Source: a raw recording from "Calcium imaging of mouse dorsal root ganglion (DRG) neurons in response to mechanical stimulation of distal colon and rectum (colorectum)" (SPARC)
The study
The authors removed mouse colorectum with its spinal nerves and T12 to S1 DRGs still connected, kept them in 32-34°C Krebs solution, and imaged the ganglia while applying mechanical and then chemical stimuli to the colorectum. The collection was made to characterise the chemosensitivity of colorectal sensory neurons and where they lie among the ganglia.

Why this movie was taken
It is one of many recordings, not chosen for what it shows, and may be uneventful. It films the L2 DRG of mouse 20200901 (saline group). VGLUT2 sensory neurons express GCaMP6f (brighter when calcium rises); widefield. According to the file name, the stimulus is graded colorectal distension (steps from 15 to 60 mmHg); onset times are not recorded. Only a small share of a ganglion's neurons serve the colon. Left: fluorescence as deposited, reduced in size. Right: the same field, aligned, showing each spot's rise over its baseline relative to its surroundings (black none, white 4%), lightly smoothed; it hides whole-field changes, and focus shifts, movement or debris can light it up; rings or crescents are probably dust. One frame in 7 of 1225 was kept (175), so brief events can be missed. No time stamps; complete recordings last about 30-35 s. Scale not recorded.

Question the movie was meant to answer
Do any neurons in this ganglion change their calcium signal during colorectal distension, and if so which, when and how strongly?

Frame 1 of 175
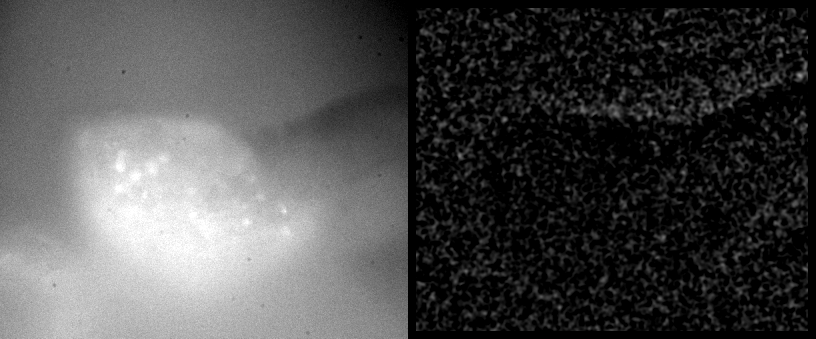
This L2 ganglion holds the cell bodies of spinal sensory neurons, each sending one axon branch to the periphery and another toward the spinal cord. Few of them, perhaps none, serve the colorectum: tracing in mice puts most distal-colon neurons in L6, with far fewer in S1 and T13-L1 (PMC11263295), so L2 lies at the edge of the splanchnic supply. In a colonic afferent, stretch of the gut wall opens mechanically gated channels in the endings and, if the depolarisation is large enough, spikes travel toward the cord. Spikes that also invade the soma open voltage-gated calcium channels, and calcium bound to GCaMP6f brightens the cell. Graded distension therefore asks which somata are recruited, and at what pressure.

At this moment the ganglion appears quiet. A cluster of somata toward one end and a scattered few toward the other stand out against diffuse fluorescence, which probably comes from out-of-focus neurons and surrounding tissue. Their brightness need not mean firing: high GCaMP expression, raised resting calcium, poor cell health or a shallow position could each produce it. None shows a discrete rise over baseline. The faint band just outside the ganglion's border is not neuronal; a second recording of this ganglion opens with the same band, so it probably belongs to the start of illumination. Whether distension has begun is unknown.

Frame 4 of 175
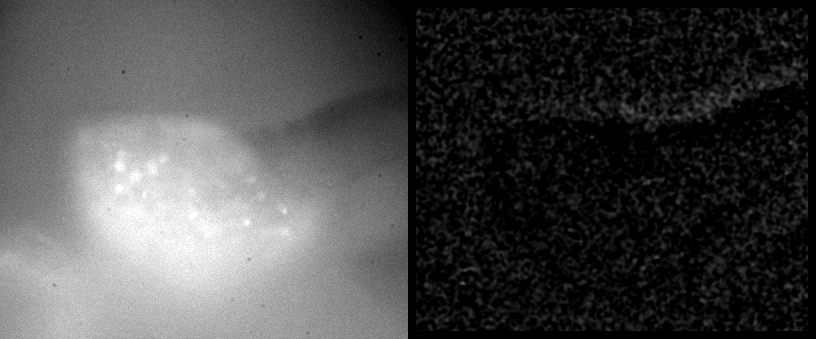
The ganglion's neurons stay quiet: no soma shows a discrete calcium rise in the change map over this interval, which probably lasts a little over half a second. The clustered cells look slightly crisper, but the whole field is dimming by a few percent as illumination begins, and the diffuse background loses light while the somata keep their brightness above it. That contrast change explains them better than calcium entry. The faint band lies in the tissue outside the ganglion, which dims faster than the ganglion itself, so uneven fading is its likeliest source.

In DRG somata recorded this way, a single spike usually raises GCaMP6f by more than 3% and the signal takes one to two seconds to return to baseline (PMC6513768). Even one spike in an in-focus cell would probably leave a tail here; activity in deep, blurred cells could be missed. The silence fits either no distension yet or no responsive colonic afferents in view.

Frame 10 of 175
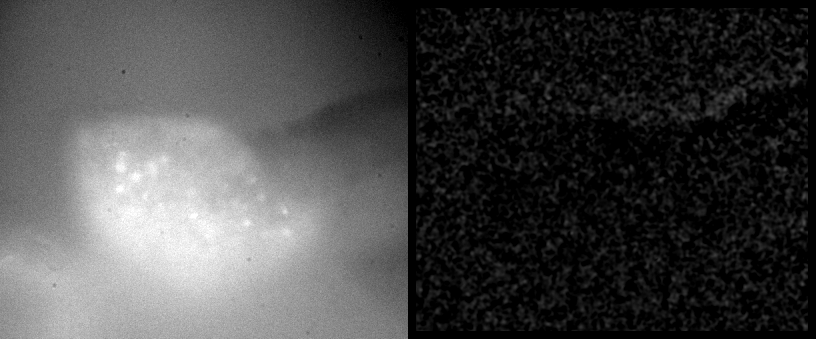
The ganglion as a whole is tugged: near the end of this interval of roughly a second, all the somata shift together within one sampled frame, by about a tenth of a soma's width, and stay there. A second recording of the same ganglion jumps at the same point, so a timed event, possibly the first distension pulling on the attached nerves, fits better than random drift.

One small, bright soma midway between the cluster and the tapered end does change. It has gained about a third in brightness above its surroundings since the first frame, while its neighbours have not. The gain began before the tug and recurs at the start of the second recording, so it is tied to the onset of illumination rather than to stretch. A light-driven change in the indicator or a calcium rise evoked by the light are both possible; refocusing should have changed its neighbours too.

The other neurons remain at rest, as expected of DRG cells without input from their endings. The band outside the border weakens together with the dimming of the whole field, which marks it as fading of the surrounding tissue.

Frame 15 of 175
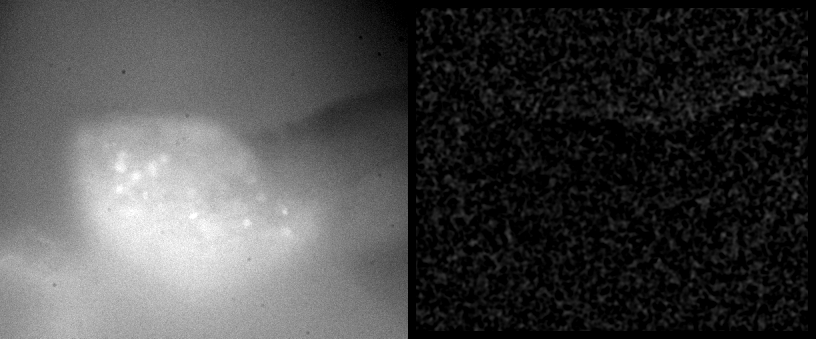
The ganglion's neurons stay at rest for roughly another second, although the ganglion is still held in its displaced position. Neither the clustered somata nor the scattered ones at the opposite end show a calcium rise that clears the noise. A faint, thin streak appears beside the scattered cells in the last frame, but it is elongated rather than soma-shaped and barely exceeds the flicker. A neuron starting to fire should next brighten as a compact spot, most strongly with repeated spikes.

The band outside the border keeps fading with the general dimming, without breaking into cell-sized spots.

If the displacement marks a first, low distension, it has not driven detectable firing in the visible cells. That would not be surprising: a large proportion of colorectal afferents in the splanchnic pathway are high-threshold nociceptors (PMC12401814), and L2 holds few colonic neurons in any case.

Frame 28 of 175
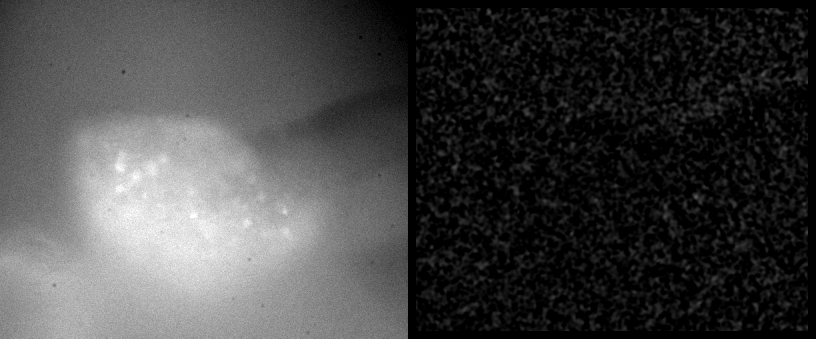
One small site among the scattered neurons at the ganglion's tapered end becomes the first candidate for calcium entry. A compact spot, rather narrower than the bright somata, emerges there, peaks within about half a second at roughly 4% above its surroundings, and then wavers at 1-3% to the end of the interval.

Such a course would fit a small or partly hidden neuron firing irregularly, each spike adding calcium before the last has cleared. Tissue movement is a poor explanation, because the ganglion made its shift well before the spot appeared and has held that position since. The spot also sits beside the nearest bright soma rather than along its edge. A fluorescent particle settling on the tissue could still look like this.

The spot begins about one and a half to two seconds after the shift. If the shift marks distension, that is late for an afferent driven directly by stretch, so any link is tentative. The clustered somata stay quiet.

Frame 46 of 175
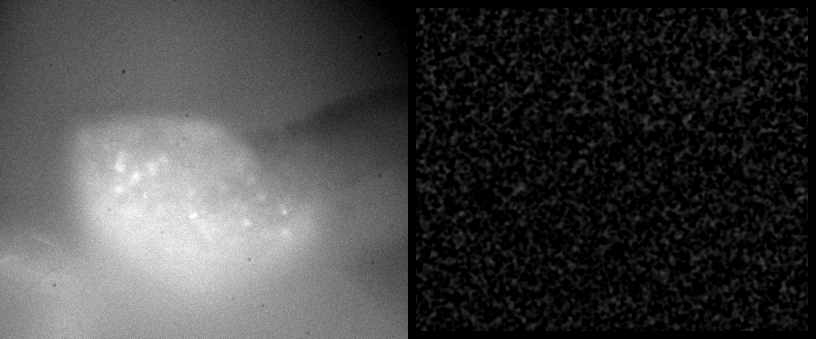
The candidate neuron at the tapered end stays bright while the ganglion moves beneath it. Its spot continues through the first third of this interval of roughly three and a half seconds, peaks again at about 3%, and fades into the noise over the next second or so. During that time the ganglion slides back to its original position, yet the spot holds its place among the cells. That argues against a shifted edge and for a real local brightening. The fade is about what GCaMP6f allows after the last spikes, though a particle leaving the surface remains possible.

The whole ganglion then shifts again, by about a tenth of a soma's width, and a second recording repeats this at the same point. If these shifts are distension steps, the candidate outlasts the first and gives no sustained response to the second, which makes a stretch-driven colonic afferent less likely than spontaneous firing.

The clustered and other scattered somata show no rise of their own.

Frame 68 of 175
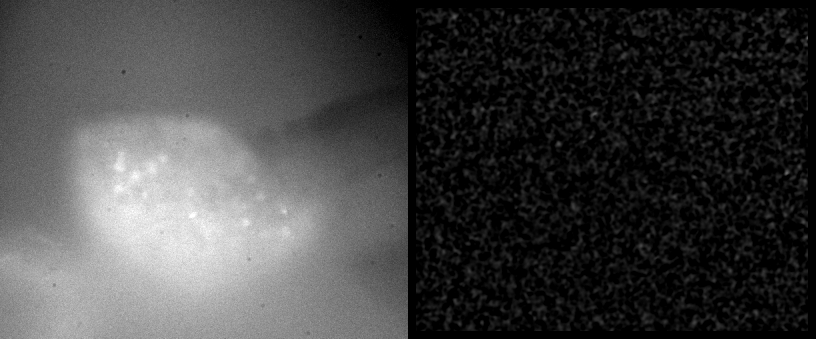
A dim or deep neuron just inside the ganglion's shoulder begins to brighten. About a third of the way through this interval of roughly four seconds, a broad patch near the upper border rises to about 1% above its surroundings and holds there to the end, although the change map shows it only as a flicker. It is wider than an in-focus soma, as light from a cell below the focal plane would be. Calcium entry in a neuron firing repeatedly would fit, since single spikes would have decayed within one to two seconds.

The ganglion stays displaced for most of the interval and slides back to its original position near the end. The patch does not follow: it appears while the tissue is still and survives the return. Movement is therefore an unlikely cause, though a slow local change in focus is not excluded.

The clustered and scattered bright somata show no rise. The earlier candidate at the tapered end stays silent. If the displacement marks a distension step, the shoulder site began about two seconds into it and did not stop with it.

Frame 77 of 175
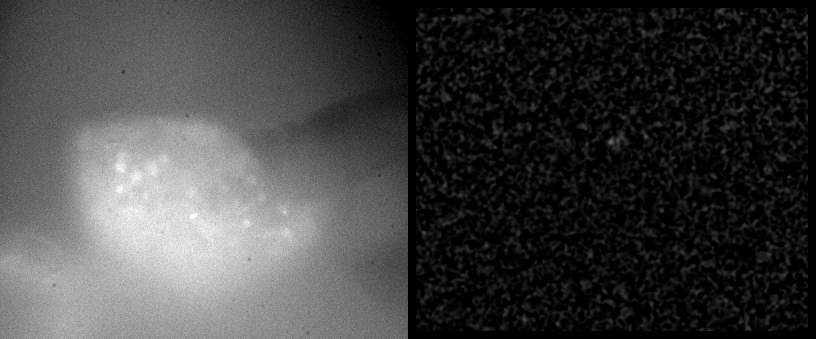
The dim or deep neuron inside the ganglion's shoulder strengthens. Its patch, already about 1% above its surroundings, climbs to nearly 2% by the end of this interval of roughly 1.7 seconds. Repeated spikes adding calcium faster than the soma clears it would produce such a climb. The broad outline suits an out-of-focus cell, whose blurred fluorescence understates the true rise.

Midway through the last part of the interval the whole ganglion shifts abruptly for a third time, further than before, by about a fifth of a soma's width. A second recording shifts at the same point. The patch's extra rise comes around this shift, so stronger firing during a higher distension is one reading; a small contribution from movement is another. The patch was bright before the shift, however, so the shift did not create it.

The clustered and scattered bright neurons show no rise of their own beyond small changes that come and go with the displacement, so any recruitment is confined to this one site.

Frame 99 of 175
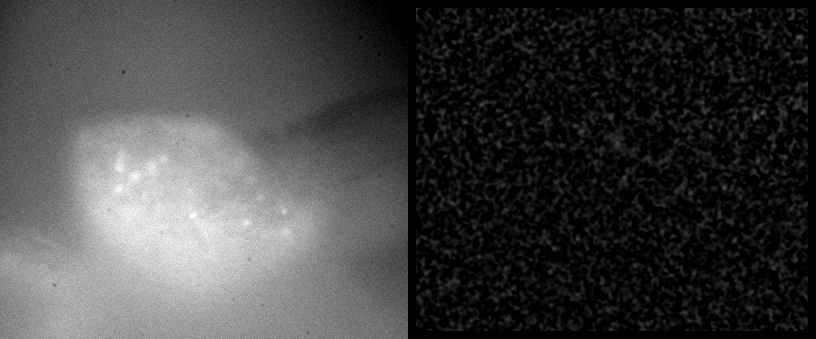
A deep or dim neuron inside the ganglion's shoulder remains the best candidate. Its patch stays at one place throughout this interval of roughly four seconds, easing from about 2% to about 1.3% above its surroundings but not fading out. Single spikes would have decayed within one to two seconds, so if calcium is the cause, the neuron kept firing, with entry roughly balanced by pumping and buffering.

A second, weaker patch rises beside it, toward the clustered cells, early in the interval, and lasts to the end at a little under 1%. It lies close to fixed dust specks, which flicker whenever tissue moves behind them, so it is less certain than the first.

The ganglion holds its third displacement until the last two frames and then slides back. The shoulder patch survives the return. The bright somata soften slightly in the last frame because they are moving; none shows a rise that outlasts the displacement.

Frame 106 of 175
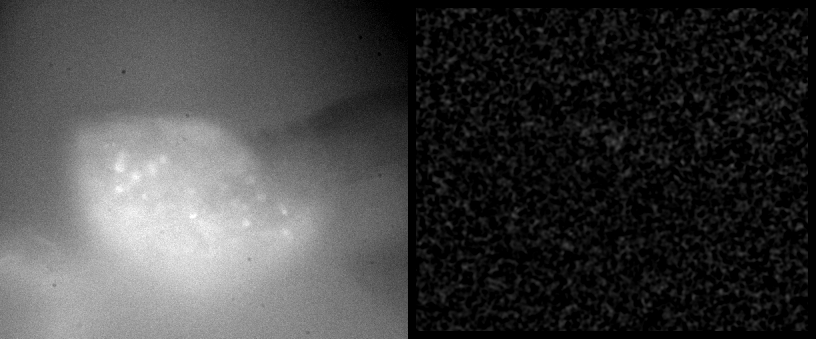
Two dim or deep neurons inside the ganglion's shoulder hold raised signals while the tissue is at rest. For nearly all of this interval of roughly 1.3 seconds the ganglion lies in its undisplaced position, the one it took between the earlier shifts. The main patch is still about 1.3% above its surroundings and the weaker neighbour a little under 1%. With the tissue in this position they are the two strongest local rises in the ganglion, so displacement cannot explain them.

If both are calcium signals, continuing low-rate firing would fit: entry repeatedly offsets clearance, so the rise neither builds nor falls. If displacement marks distension, this firing continues without it, which argues against a simple pressure response and for spontaneous activity or a long afterdischarge. A slow local change in focus remains possible, and no soma is distinct at either site.

The clustered and scattered bright somata show no rise. A cell that had fired during the last displacement should still carry a fading tail here, and none does. The ganglion starts to shift again in the final frame.

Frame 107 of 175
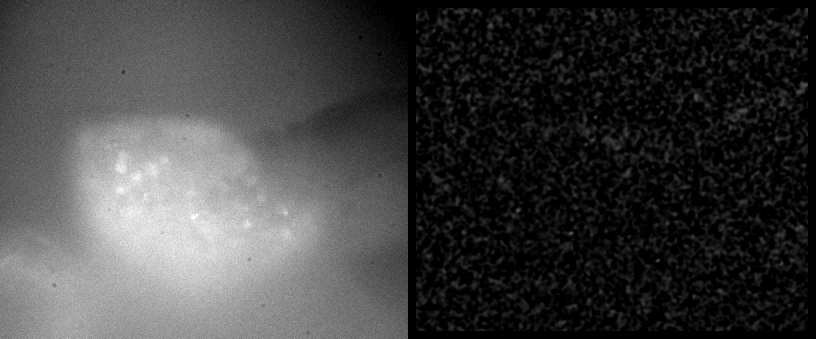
The whole ganglion is tugged for the fourth time, and further than before: the bright somata at both ends shift together by about a quarter of a soma's width across these two frames. A second recording of this ganglion makes the same jump one sampled frame earlier. Distension pulling on the attached nerves is now a reasonable explanation, because each of the last two shifts has been larger than the one before, although no pressure trace confirms it.

The two candidates inside the shoulder keep their faint rises. This interval of about a fifth of a second is too short for GCaMP6f to clear much calcium, so their persistence says little about firing now. The band along the neighbouring tissue border, outside the ganglion, returns as a faint patch. No sensory soma is visible there, so movement of the border is its likeliest source. Movement can make signals of this size at edges, but the shoulder patch was equally bright before the tissue moved.

The clustered and scattered somata show no rise that can be separated from the shift.

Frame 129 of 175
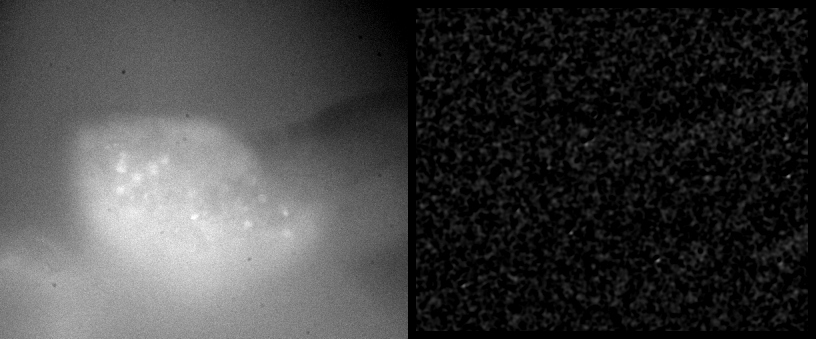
The candidate neurons inside the ganglion's shoulder lose their raised signals over roughly four seconds. The main patch stays above 1% for the first second or so and then falls into the noise over the next one to two seconds; the weaker neighbour follows. A neuron that stopped firing would dim at about this rate, since GCaMP6f in DRG somata takes one to two seconds to recover (PMC6513768). The ganglion holds a steady displacement all this time, so the fade did not come with a shift. If the displacement marks the strongest distension so far, the candidate falls silent during it, the opposite of what a pressure-driven afferent should do.

Several bright scattered somata and one at the edge of the cluster gain about 1% during the same period. They switch on within a frame or two of the shift and then stay flat, as do the tiny slanted specks where tissue has moved relative to fixed dust. The second recording shows much the same pattern, so displacement explains them better than calcium.

The border band outside the ganglion also spreads while the tissue is displaced.

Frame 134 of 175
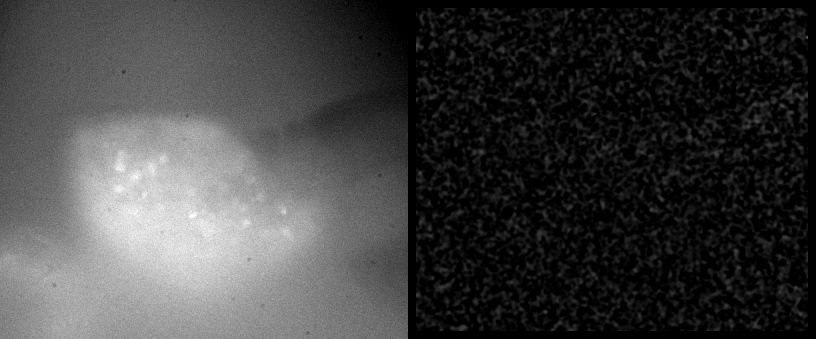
The ganglion is released from its largest displacement: about two-fifths of the way through this interval of about a second, all the bright somata slide back together, and the slanted specks around fixed dust vanish with them. This is the fourth shift and return at regular spacing, about six seconds from one onset to the next, and the second recording repeats the sequence. Distension in four steps of five seconds each, as used in a similar preparation (PMC6513768), would produce this rhythm, and the third and fourth pulls were progressively larger. The displacement therefore probably reports when the colon was distended, although no pressure trace confirms it.

The ganglion's neurons stay quiet. The small gains seen in several bright somata during the displacement drop almost at once on release, faster than GCaMP6f clears calcium, which confirms them as movement. No in-focus soma carries a fading tail of the kind that firing at the highest pressure should leave. Neither shoulder candidate regains its rise.

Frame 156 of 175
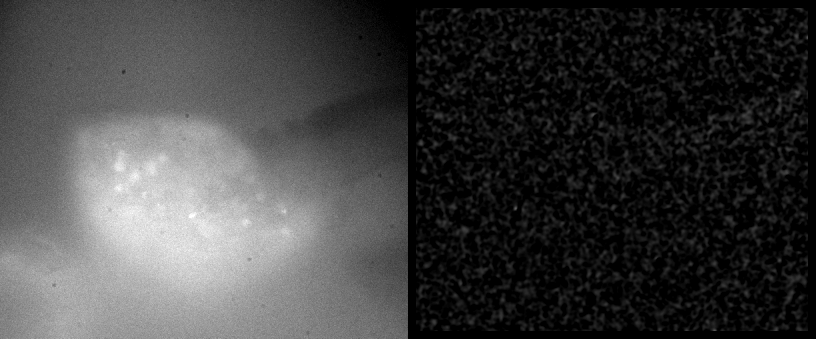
The ganglion's neurons stay at rest for roughly four more seconds: neither the clustered nor the scattered bright somata show a calcium rise above the noise, and the two shoulder candidates do not return. If those cells fired earlier, they have now been silent longer than the one to two seconds GCaMP6f needs to fade, so ongoing firing there is unlikely. A brief burst from a deep cell remains possible.

The ganglion settles slowly after its release, without another abrupt shift, which fits the end of distension. Some bright somata look softer at the end without gaining calcium signal, and tiny specks light up again. One, just below the clustered somata, coincides with a dark dust mark and is much smaller than a soma, so it is not a neuron being recruited. The border band also lingers weakly.

Nearly nine-tenths of the recording has passed. The pressure steps have probably all been delivered, so the visible neurons include few or no colonic afferents driven strongly enough to load their somata with calcium.

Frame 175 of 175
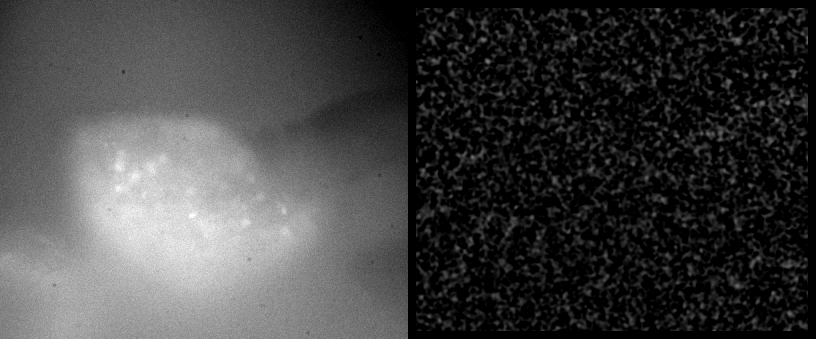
The ganglion's neurons end the recording at rest: over the last three and a half seconds or so, neither the clustered nor the scattered bright somata show a calcium rise, and the shoulder candidates stay silent. The last frame brightens in fine grain everywhere, including outside the ganglion, as the first frame did. That is noise, probably from less smoothing at the ends of the record, and not many neurons firing together. The border band outside the ganglion still lingers weakly, without soma-sized spots.

Across the sampled movie, no neuron gives a convincing distension response. The rises at the shoulder and the tapered end are real local brightenings that movement does not explain, and could be firing in dim or deep cells, but neither follows the four displacements that probably mark distension. This does not show that L2 lacks colonic afferents: they may be out of focus, or may fire too little to load the soma with calcium. Cells firing steadily throughout would merge into their own baseline. A response falling entirely between sampled frames is unlikely for an in-focus cell, because GCaMP6f takes one to two seconds to fade (PMC6513768).

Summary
Sensory neurons in the L2 ganglion send one axon branch to peripheral tissue and another to the spinal cord. When stretch makes a colorectal ending fire, spikes that invade the soma open calcium channels, and GCaMP6f brightens. In this movie of about 30-35 s (times below are estimates), the ganglion is tugged four times, at frames 9, 41, 74 and 106, and released by about frames 36, 66, 99 and 131. The later pulls are larger, up to a quarter of a soma's width. A second recording of the same ganglion repeats the sequence within a frame or two, and the rhythm matches four 5 s pressure steps used in a similar preparation (PMC6513768), so the tugs probably mark distension. The clustered and scattered bright somata show no calcium rise that outlasts a tug. A compact spot at the tapered end brightens at about 3-8 s (frames 17-42, up to 4%). A broad patch inside the shoulder rises from about 9-10 s (frame 53), peaks near 2% around frames 76-85 and fades by about 24 s (frame 121), with a weaker neighbour from about frame 82. Both main sites hold through a release, so movement does not explain them. The last seconds are quiet; fine grain across the final map is noise.

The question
No neuron in the sampled frames shows a calcium change that can be assigned to distension. The shoulder site is the strongest local rise: about 1.4% on average over some 10-12 s, well above the noise at comparable places. But it starts late in the second presumed step, continues through two releases, and fades during the fourth and largest. The tapered-end site appears one and a half to two seconds into the first presumed step, outlasts it and gives no sustained response to the stronger ones. Neither rises in the second recording. Spontaneous firing in dim or deep cells fits better than a pressure response; a drifting particle or a slow local focus change is not excluded. Gains of about 1% in several in-focus somata switch on and off with the tugs, faster than calcium clears, and are movement. Strong responses in the in-focus somata are therefore unlikely, whereas in an L6 recording of the same collection many somata brighten strongly and in steps. This agrees with tracing that puts distal-colon neurons mainly in L6, with fewer in S1 and T13-L1 (PMC11263295). Weak or out-of-focus responses remain possible, and the step times are inferred, not recorded.

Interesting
First, the ganglion's own displacement seems to record the stimulus. If so, archived recordings without pressure traces could be timed from it. My confidence is fairly high here; a recording with synchronised pressure would test it.

Second, the shoulder patch lasts 10-12 s and has a possible neighbour. It could be low-rate firing in adjacent deep neurons, whether spontaneous or an afterdischarge. I am confident that it brightens locally, but not why. Repeated recordings at a deeper focal plane, with and without distension, would tell.

Third, a small soma midway between the cluster and the tapered end gains about 40-50% in brightness above its surroundings in the first two to three seconds, then stays bright. Its neighbours do not change, and it does the same at the start of the second recording, so refocusing is unlikely and illumination onset is the likely trigger. A photophysical change or a light-evoked calcium rise could each do it; starting the light with calcium removed, or varying its intensity, would separate them.

Fourth, a few somata stay bright throughout without transients. They may express more GCaMP, hold higher resting calcium, or be damaged; steady firing is also possible. A calcium-insensitive reference fluorophore, a viability dye, and nerve stimulation or high potassium would separate these causes.

